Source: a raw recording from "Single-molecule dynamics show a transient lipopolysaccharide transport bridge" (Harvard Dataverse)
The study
The authors image single dye-labelled Lpt subunits (LptA, B, C, D or E) in bacteria, inferred to be live Escherichia coli. By general knowledge, these proteins carry LPS from the inner to the outer membrane. Some recordings are for tracking (0.1 s per frame), others for spot lifetimes (0.5-1.3 s per frame).

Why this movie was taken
It is one of several recordings of labelled LptB, the cytoplasmic ATPase of the inner-membrane complex, in cells carrying an arabinose-inducible LptC-LptA fusion. Here the fusion is induced, according to the file name; uninduced recordings are the control. The LptB label is inferred from strain numbers; tag and dye are unknown. Grey is LptB fluorescence in TIRF, which lights only the cell side next to the coverslip; cell outlines are not shown. One panel, 150 frames 0.50 s apart (0-74.8 s), the start of a 200 s recording; no stimulus during the movie. A spot-rich 30.7 µm crop, 0.080 µm per pixel, smoothed and background-subtracted, with fixed contrast; the brightest objects saturate. No bleach or drift correction. Spots can vanish by bleaching, blinking or leaving the lit zone; some may be dye on the glass. Brightness and spot counts cannot be compared between movies.

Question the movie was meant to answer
With the fusion induced, how long do individual LptB spots remain visible, and do they stay in place or move?

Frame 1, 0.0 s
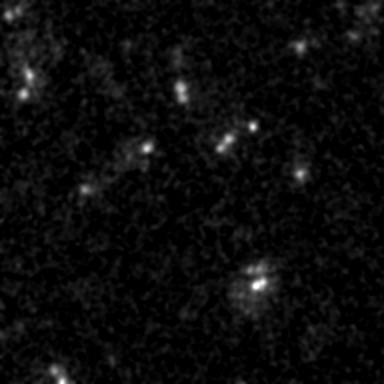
LptB is the cytoplasmic ATPase that powers LPS export. From other work, an LptB dimer sits beneath LptF and LptG in the inner membrane, and its ATP cycles drive LPS out of the bilayer and up through LptC. LptA then links LptC to LptD/LptE in the outer membrane, forming a protein bridge across the periplasm. An inner-membrane complex not joined to a bridge should diffuse in the membrane, whereas one joined to the nearly immobile outer-membrane proteins should be held in place. Here the cells have been induced to make LptC fused to LptA, which could change how bridges form or how long they last, and the label asks how long LptB stays in one spot.

At the start, LptB appears as about a dozen or more compact spots. Several lie in pairs roughly 1-1.5 µm apart, close enough to share one cell, though no outlines confirm this. Spots this sharp suggest molecules that barely moved during the exposure, probably complexes held at the membrane, but dye on the glass could look the same. One group is much brighter and sits in a haze a few micrometres wide, perhaps a cell with several labelled LptB molecules, some mobile or deeper. A single frame cannot show lifetime or movement.

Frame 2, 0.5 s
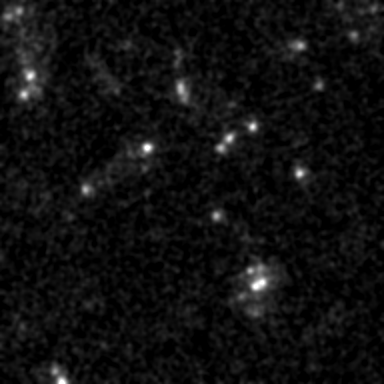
Most labelled LptB stays put over this half second, as expected if the complexes are held in place. The close pairs, the isolated spots and the bright core of the hazy group all reappear within about 0.1-0.2 µm of where they were. That is only weak evidence for bridge attachment, because a large membrane complex diffusing at a few hundredths of a µm² per second would move only about 0.2-0.3 µm in this time, and dye on the glass would not move at all.

One compact LptB spot appears where there was no signal above background, with no neighbour close enough to have moved there. A mobile LptB may have been captured into a membrane complex, but a dye leaving a dark state, or a molecule entering the lit zone or landing on the glass, would look the same. Around the bright core, the fainter signal rearranges while the core holds, which fits a mobile pool beside held molecules, though noise could contribute.

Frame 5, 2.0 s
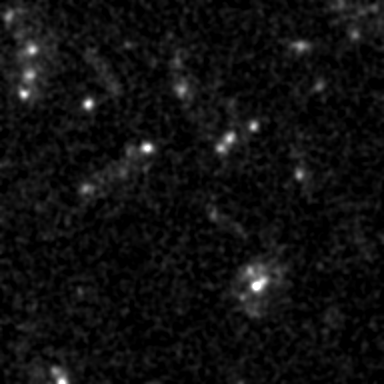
Most LptB molecules are still held in place after another 1.5 s. The row of three spots and the bright spot at one end of a faint band about 6 µm long stay within roughly 0.1 µm, whereas a slowly diffusing membrane complex should have wandered about 0.4 µm. This strengthens the case for immobile LptB, though it does not separate bridge-bound complexes from dye on the glass.

The dim bands are probably bacteria, singly or end to end, whose mobile LptB blurs during each exposure. Two new LptB spots appear abruptly by 1.5 s and hold at 2.0 s. The one in line with the existing pair, within weak haze, could be a molecule captured from such a pool. The other lies about 2.5 µm from the nearest faint band, so glass-bound dye is a real alternative. Meanwhile one isolated LptB spot fades into weak, elongated signal; release from its site or bleaching could explain it.

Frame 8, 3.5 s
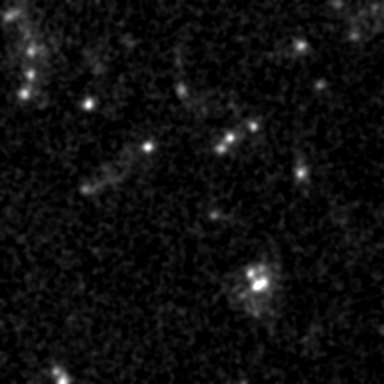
Two populations of LptB now look distinct: one held in place and one that keeps moving. Along the 6 µm band, the LptB spots at both ends hold to about 0.1 µm while the faint signal between them redistributes every half second. That fits LptB diffusing through the cell or membrane during each exposure, beside complexes probably anchored through a bridge, though some spots could still be dye on the glass. In the bright group, LptB resolves into several compact spots about 1 µm or less apart, including one beside the core that sharpens, so at least some of that haze surrounds separate, slow complexes.

Where weak, elongated LptB signal lay at 2.0 s, nothing stands out at 2.5 or 3.0 s, and a compact spot returns at nearly the same site at 3.5 s. If this is the fading spot noted earlier, permanent bleaching of a single dye is unlikely: blinking, or LptB leaving and being recaptured there, fits better. Such gaps could make a visible lifetime shorter than the true residence time.

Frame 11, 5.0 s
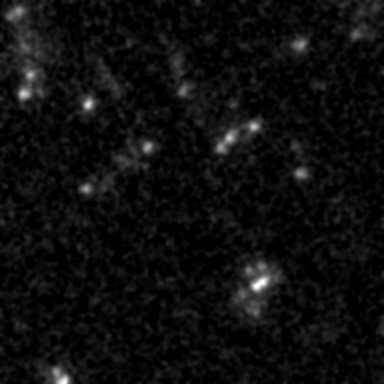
Some LptB molecules now leave the held population while others beside them stay, so the visible dwell times differ from site to site. In the left-hand chain of spots, the uppermost of three neighbouring LptB spots is sharp at 4.0 s, weak at 4.5 s and replaced by haze at 5.0 s, while the two below hold position. Release into the mobile pool would look like this, but haze was already there and one bleaching dye would too. The spot beside the bright core also fades while the core persists, and an isolated weak spot is lost by 4.5 s.

Faint LptB signal about 3 µm long ends at a held spot near the top centre, which probably places that spot in a cell rather than on bare glass. At the upper end of the 6 µm band, the LptB spot dims at 5.0 s without moving; several held spots dim or broaden together then, so a slight focus change is likelier than synchronous release.

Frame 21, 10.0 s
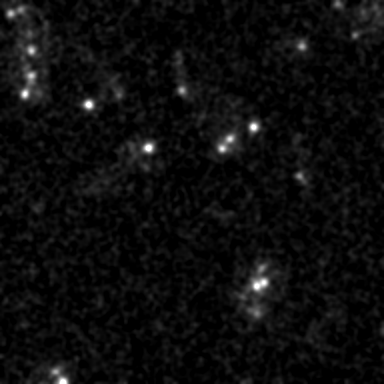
LptB held at one place is now outlasting LptB at another within what is probably the same cell or end-to-end pair. At the lower end of the 6 µm band, the LptB spot weakens by 6.0 s and is gone by 6.5 s, while the upper one persists to 10.0 s. Mobile LptB still fills the band at 8.5-9.0 s, so this loss is local: release into that pool or bleaching would explain it, a focus change would not. Focus does explain the dimming at 5.0 s, because the surviving held spots sharpen together by 6.0 s.

The isolated LptB right of the central pair loosens: it fades from 7.5 s, merges into a faint streak a few micrometres long by 8.5 s and is weakly compact again by 9.5 s. LptB moving along a cell and being held there again would look like this, although focus dips slightly at 8.5-9.0 s. In the left chain, a compact LptB spot reforms by 6.0 s near where haze had replaced one, blurs at 7.5 s and returns about 0.2 µm away. Recapture or a second molecule fits better than permanent bleaching. The bright core resolves into two LptB sites about 0.7 µm apart. Several other spots stay within 0.1 µm over 5 s, when slow membrane diffusion predicts roughly 0.8 µm, so these are anchored or on glass.

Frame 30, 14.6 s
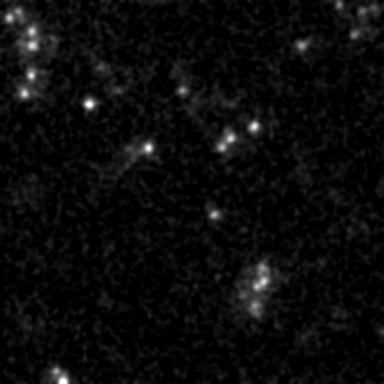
LptB now appears to pass from moving to held within one small region. Between the central pair and the bright group, LptB is a weak smear 1-2 µm wide from 10.0 to 12.0 s, then a compact spot by 12.6 s that stays put to 14.6 s. It sits within about 0.2 µm of where LptB was held in the first 4 s. This is the clearest capture so far: spots nearby do not sharpen with it, which argues against focus, and the preceding smear makes simple unblinking or dye landing on glass less likely. A different molecule could have appeared there, but the return to the same place suggests a docking site that can be used again.

To the right, LptB also returns to an earlier site: a weak signal sharpens by 12.0 s where LptB was held until about 7 s, broadens at 14.1 s and is gone at 14.6 s, a stay of only a few seconds. Release fits the broadening, but bleaching remains possible. In the left chain, the re-formed LptB spot dissolves by 11.0 s, and two spots about 1 µm apart appear by 14.1 s, suggesting repeated exchange with the mobile pool. Meanwhile the central pair and several single spots have held throughout, so visible dwell times range from seconds to more than 14 s.

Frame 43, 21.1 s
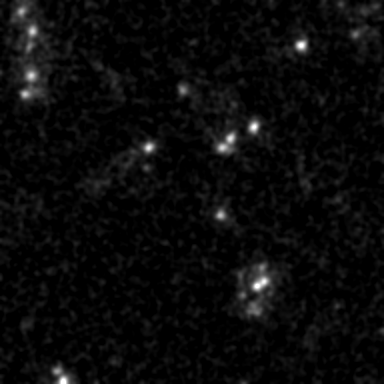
LptB appears to let go and be held again about 0.4 µm away. The molecule captured by 12.6 s, between the central pair and the bright group, holds through 16.1 s, becomes a weak smear at 16.6 s and is compact again by 17.6 s at the new site, where it stays to 21.1 s. Neighbouring spots do not shift with it, so drift or focus cannot explain this, and a blinking dye on glass would return to the same place. Release, brief diffusion and recapture fits, probably as one bridge breaks and another forms. The new spot is about a third brighter, however, so a second LptB may have joined or replaced the first.

Right of the central pair, where held LptB was lost by 14.6 s, a faint streak about 4 µm long fills a rod-like outline at 15.1 s and again by 17.6 s. Release into that cell fits, but the streak carries well under the lost signal, so bleaching of the held LptB beside other mobile molecules is also possible. The bright isolated LptB spot right of the left chain persists to 20.1 s and is gone at 21.1 s; with no mobile pool around it, bleaching, blinking or loss from glass is as likely as release. In the left chain, one of two neighbouring LptB spots weakens from 16.6 s while the other holds. The LptB at the upper end of the 6 µm band has stayed throughout, so some holds exceed 21 s.

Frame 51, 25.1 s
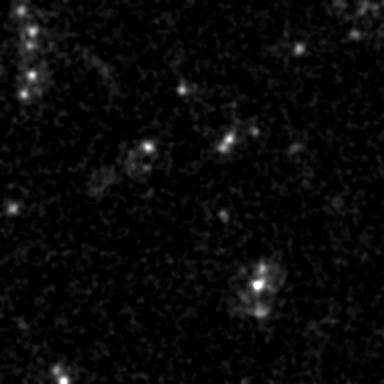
Held LptB is now being lost in abrupt, partial steps, and different sites lose it at different times. The bright LptB spot just right of the central pair holds through 23.1 s, weakens slightly at 23.6 s, and by 24.1 s only a weak spot remains, about 0.4 µm away. Neighbours stay put, so drift is excluded. Two closely spaced molecules, one lost by release or bleaching, would explain this; release and recapture nearby remains possible. At upper right, extra brightness that had arrived only at 20.6 s is gone by 22.1 s, and LptB at its earlier level settles about 0.25 µm off; a second LptB that joined for about 1.5 s, or a dye blinking on, would fit. In the bright core, one of two sites is gone by 22.6 s while the other persists.

The LptB recaptured by 17.6 s falls to roughly half by 23.1 s, and what remains sits about 0.25 µm from the brighter position. One dye bleaching on a dimer held in place would not move the signal, so loss of one of two neighbouring LptB molecules fits better, though a short hop is possible.

Gains continue: LptB appears at the far left by 22.6 s and holds its site, though with no clear pool around it, glass-bound dye is a real alternative. The 6 µm band keeps both its held LptB and its shifting mobile pool.

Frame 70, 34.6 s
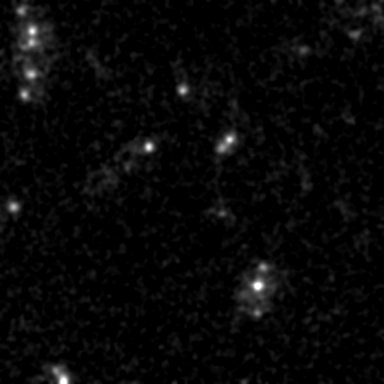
Most held LptB stays anchored for another 9.5 s, so the slowest releases take longer than this. LptB at the upper end of the 6 µm band has now kept its site for about 35 s while the mobile pool beside it keeps redistributing, which supports anchoring within a cell there rather than dye on glass.

The bright core shows that even a long hold can flicker: its LptB dims at 30.1 s, then is bright again at the same site by 31.6 s. The band and central-pair LptB stay sharp, so focus cannot explain it; a blinking dye fits best, with replacement at the same site less likely.

The remnant LptB right of the central pair weakens by 28.1 s and is gone by 30.1 s, through release or bleaching. At upper right, LptB weakens at 27-28 s, is bright at 29.6 s, and leaves its site from 32.6 s, with only weak signal back at 34.6 s, perhaps intermittently mobile. The dim LptB left near the recapture site neither recovers nor moves by more than about 0.1 µm, so it is a long hold in its own right.

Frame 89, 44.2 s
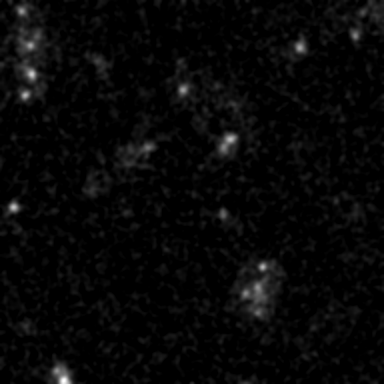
Held LptB loses signal in steps, and at the longest-lived site the step is probably partial. At the upper end of the 6 µm band, LptB drops sharply by 35.6 s, and a signal about half as bright stays at the same place to 44.2 s. The bright core and the brighter LptB of the central pair stay bright then, so focus is not the cause; bleaching of one of two or more dyes, or release of one complex from a shared site, would fit. The dimmer LptB of the central pair also halves at 35.1 s, but it recovers at the same place from 42.7 s, so blinking or exchange fits better there. The mobile pool still fills the band.

In the left chain, the lower of two adjacent LptB molecules flickers near 39 s and recovers by 40.2 s; the upper is then lost by 41.7 s as the lower weakens, leaving haze and, by 44.2 s, one weak spot. Release and recapture or bleaching could explain this, while the two LptB spots below hold.

The bright core flickers again, dim from 40.7 s, fully back for one frame at 42.7 s and dim to 44.2 s, which favours blinking. At upper right, LptB sharpens by 36.1 s and holds for 8 s, consistent with recapture. The dim LptB near the earlier recapture site also keeps its place.

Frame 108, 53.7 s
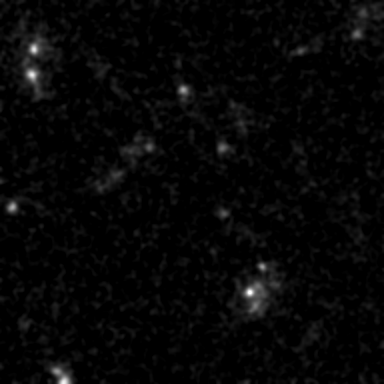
LptB lets go at upper right in the way a bridge break predicts: the held signal is replaced by a moving one. Recaptured by 36.1 s, LptB there drops out for under a second at 46.2 s, is compact again from 47.2 to 50.7 s, weakens by 52.2 s and is an elongated smear about 2 µm long at 53.7 s. Other spots are sharp then, so focus is not the cause. Bleaching alone would leave no smear, though a second mobile molecule could have entered.

In the central pair, the brighter LptB, one of the longest-held, persists to 52.7 s and is gone at 53.2 s. Its dimmer partner about 1 µm away remains; no smear follows, so bleaching is as likely as release.

The left chain both loses and gains: its lowest LptB is lost by 49.2 s and its topmost by 53.2 s, while the weak spot among haze becomes compact from 45.7 s, probably by capture. A neighbour about 1 µm above it is compact for only about 2 s, from 50.2 to 51.7 s.

In the bright group, LptB brightens first at one site (46.2-47.7 s), then about 0.9 µm away (48.7-53.7 s). Blinking of separate molecules or exchange between sites would explain this better than one flickering dye.

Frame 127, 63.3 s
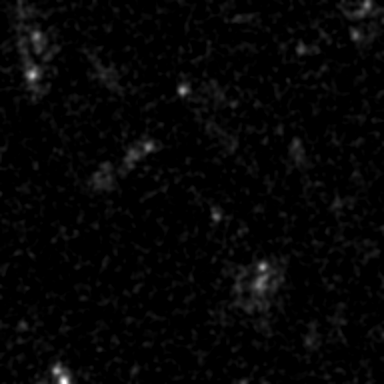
Capture and release now play out beside a persistent hold in the 6 µm band. A second LptB becomes compact by 55.7 s, settles about 0.8 µm from the dim long-held one, loosens at times, and after a last sharp moment at 62.8 s leaves only band haze by 63.3 s, while its neighbour stays. A stay of about 7 s next to one of about a minute suggests that sites in one cell, or end-to-end pair, turn over independently, though two dyes could also bleach at different times.

At upper right, the smear of 53.7 s is compact again at 54.2 s within about 0.2 µm of the former site, holds for about 2 s and then alternates between weak and compact. Release and recapture fit better here than bleaching. Near the earlier recapture site, the dim LptB signal doubles at 58.2 s and shifts about 0.25 µm toward its earlier bright position, as if a second LptB joined. All of this signal is lost by 60.2 s, and by 63.3 s LptB is back about 0.6 µm from its 53.7 s site.

The far-left LptB, held since about 22 s, vanishes by 59.7 s without a smear, and the last of the central pair is gone by 55.7 s; bleaching could explain both. In the bright group, one LptB held for about 11 s is lost in one step by 59.7 s, while another holds. In the left chain, the LptB captured at 45.7 s is lost by 61.2 s, while the one below stays.

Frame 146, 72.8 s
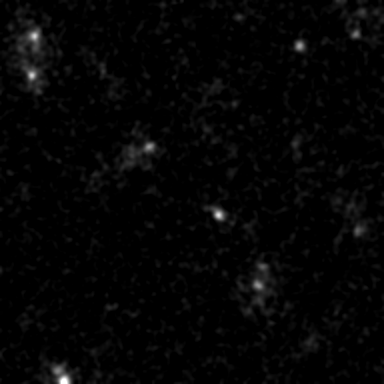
Capture now outpaces loss in several places, while the longest-held LptB stays put. At upper right, weak LptB signal sharpens at the same site by about 66 s and holds to 71.3 s, then shifts about 0.25 µm; capture fits, though an unblinking dye could look similar. Near the right edge, LptB becomes compact by 69.8 s within faint, shifting haze, probably capture from a mobile pool.

Between the former central pair and the bright group, LptB brightens by 64.3 s and stays bright at that place to 72.8 s. Allowing for drift, it sits about 0.2 µm from where LptB was held at 12.6-16.1 s and 0.4-0.5 µm from the dim LptB that was lost by 60 s. A newly captured LptB using an old site again fits better than recovery of the dim molecule's dye.

In the left chain, two LptB spots give way to one, then only haze at 69.8 s, and one is compact again by 71.3 s, while the LptB below holds: sites probably turn over independently. The top-centre LptB is gone by 66.8 s, by bleaching or release. In the bright group, the upper LptB, steady for over 30 s, dims from 71.8 s. At the band's upper end, dim LptB has now kept its site for about 73 s as the pool beside it redistributes.

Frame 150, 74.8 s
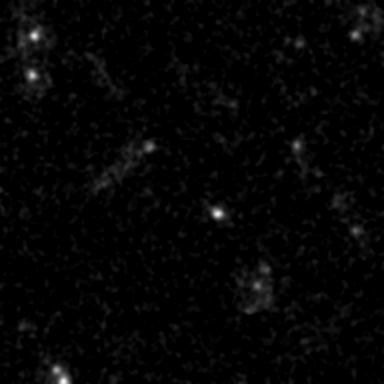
Capture and release both continue to the end. Right of the former central pair, LptB is a weak streak at 72.8 s, sharpens by 73.8 s and holds to 74.8 s, with faint signal trailing about 2 µm below. That fits capture of mobile LptB within one cell, the same one that held LptB about 2.4 µm away until 14 s. In the bright group, the upper LptB, held at its site for more than 30 s, is compact at 73.8 s and only haze at 74.3 s, which looks like release from a long hold, although bleaching over a mobile pool would look similar; the lower one dims but keeps its site. The isolated LptB at upper right fades over 2 s without a smear, so bleaching, blinking or release could explain it. The reoccupied site above the bright group stays bright, and LptB at the band's upper end still holds beside a pool that fills the band.

With the fusion induced, visible holds therefore range from about 2 s to roughly 75 s, and LptB both stays and moves. Anchoring through bridges is the likely cause of the long holds in cells. Total signal has fallen by about two thirds since the first seconds, so bleaching must end many of these visible holds, and the fusion's effect needs the uninduced control.

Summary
LptB is the ATPase that powers LPS export at the inner membrane. From other work, a complex joined through LptC and LptA to LptD/LptE in the outer membrane should be held in place, while an unjoined complex should diffuse; the inner-membrane protein TolA likewise slows when a colicin links it to an outer-membrane protein [PMC5852019]. Both behaviours appear. About a dozen LptB spots are held at 0.0 s, and faint bands, probably cells, carry LptB that redistributes between frames. Capture is clearest at 12.6 s, when a smear between the central pair and the bright group becomes a compact spot. By 17.6 s LptB has loosened and is held about 0.4 µm away, perhaps joined by a second molecule. At upper right, held LptB gives way to a smear by 53.7 s and is compact again at 54.2 s, as release and recapture would. Many other losses leave no smear (far left by 59.7 s), and total signal falls by about two thirds, so bleaching fits these equally well. Brightness recoveries show that dye blinking or molecular exchange also occurs. By 74.8 s the early central pair is gone, yet LptB still holds at the upper end of the 6 µm band and at one left-chain site.

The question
Partly answered. Visible holds range from about 2 s (right of the central pair, 12.0-14.1 s; left chain, 50.2-51.7 s) through roughly 7 s (second LptB in the band, 55.7-62.8 s) and more than 30 s (upper bright group, to 73.8 s) to at least 75 s (band end, one left-chain site and the bottom-left pair, 0.0 and 74.8 s). The longest are cut off at both ends of the movie. These stay within about 0.25 µm, mostly shared drift, where slow membrane diffusion predicts about 3 µm. Other LptB moves within bands (5.0, 15.1, 53.7, 74.8 s), and a few molecules appear to switch. The movie cannot give true residence times, because bleaching and blinking are uncorrected and some spots may be on glass: the bright spot right of the left chain and the far-left one lie outside every cell-like outline. Two uninduced recordings also contain sites held for the whole 75 s and lose a similar share of their signal, so long holds do not by themselves show an effect of the fusion.

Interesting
First, long-held LptB sits at the end of the band (0-74.8 s). Bridges might last longer near poles, where older outer-membrane proteins gather as cells divide [PMC9242858]. Low confidence: this is one site, and the top-centre hold is no second example, because averaged signal continues on both sides of it. Cell outlines and mapping hold time against pole position would test it.

Second, LptB returns to or near earlier sites, notably in the left chain and in the short rod above the bright group, where one place is occupied at 0.5-4 s, 12.6-16.1 s and 63-75 s, within about 0.2 µm. LptD/LptE may form lasting docking sites that successive inner-membrane complexes reuse. Moderate to low confidence, because blinking mimics return; two-colour tracking of LptB and LptD, with a dye-blinking control in fixed cells, would test it.

Third, by 74.8 s the bright group's mobile LptB outlines an oval about 3 by 4.4 µm, wider than a typical E. coli cell, and the left chain also lies in a wide outline, while other cells here are narrow rods. It could be a swollen cell, perhaps stressed by the fusion. Two or more adjacent cells seem likelier, because wide patches in uninduced recordings resolve into packed narrow rods. Low confidence; phase contrast and membrane dye in induced and uninduced cells would decide.

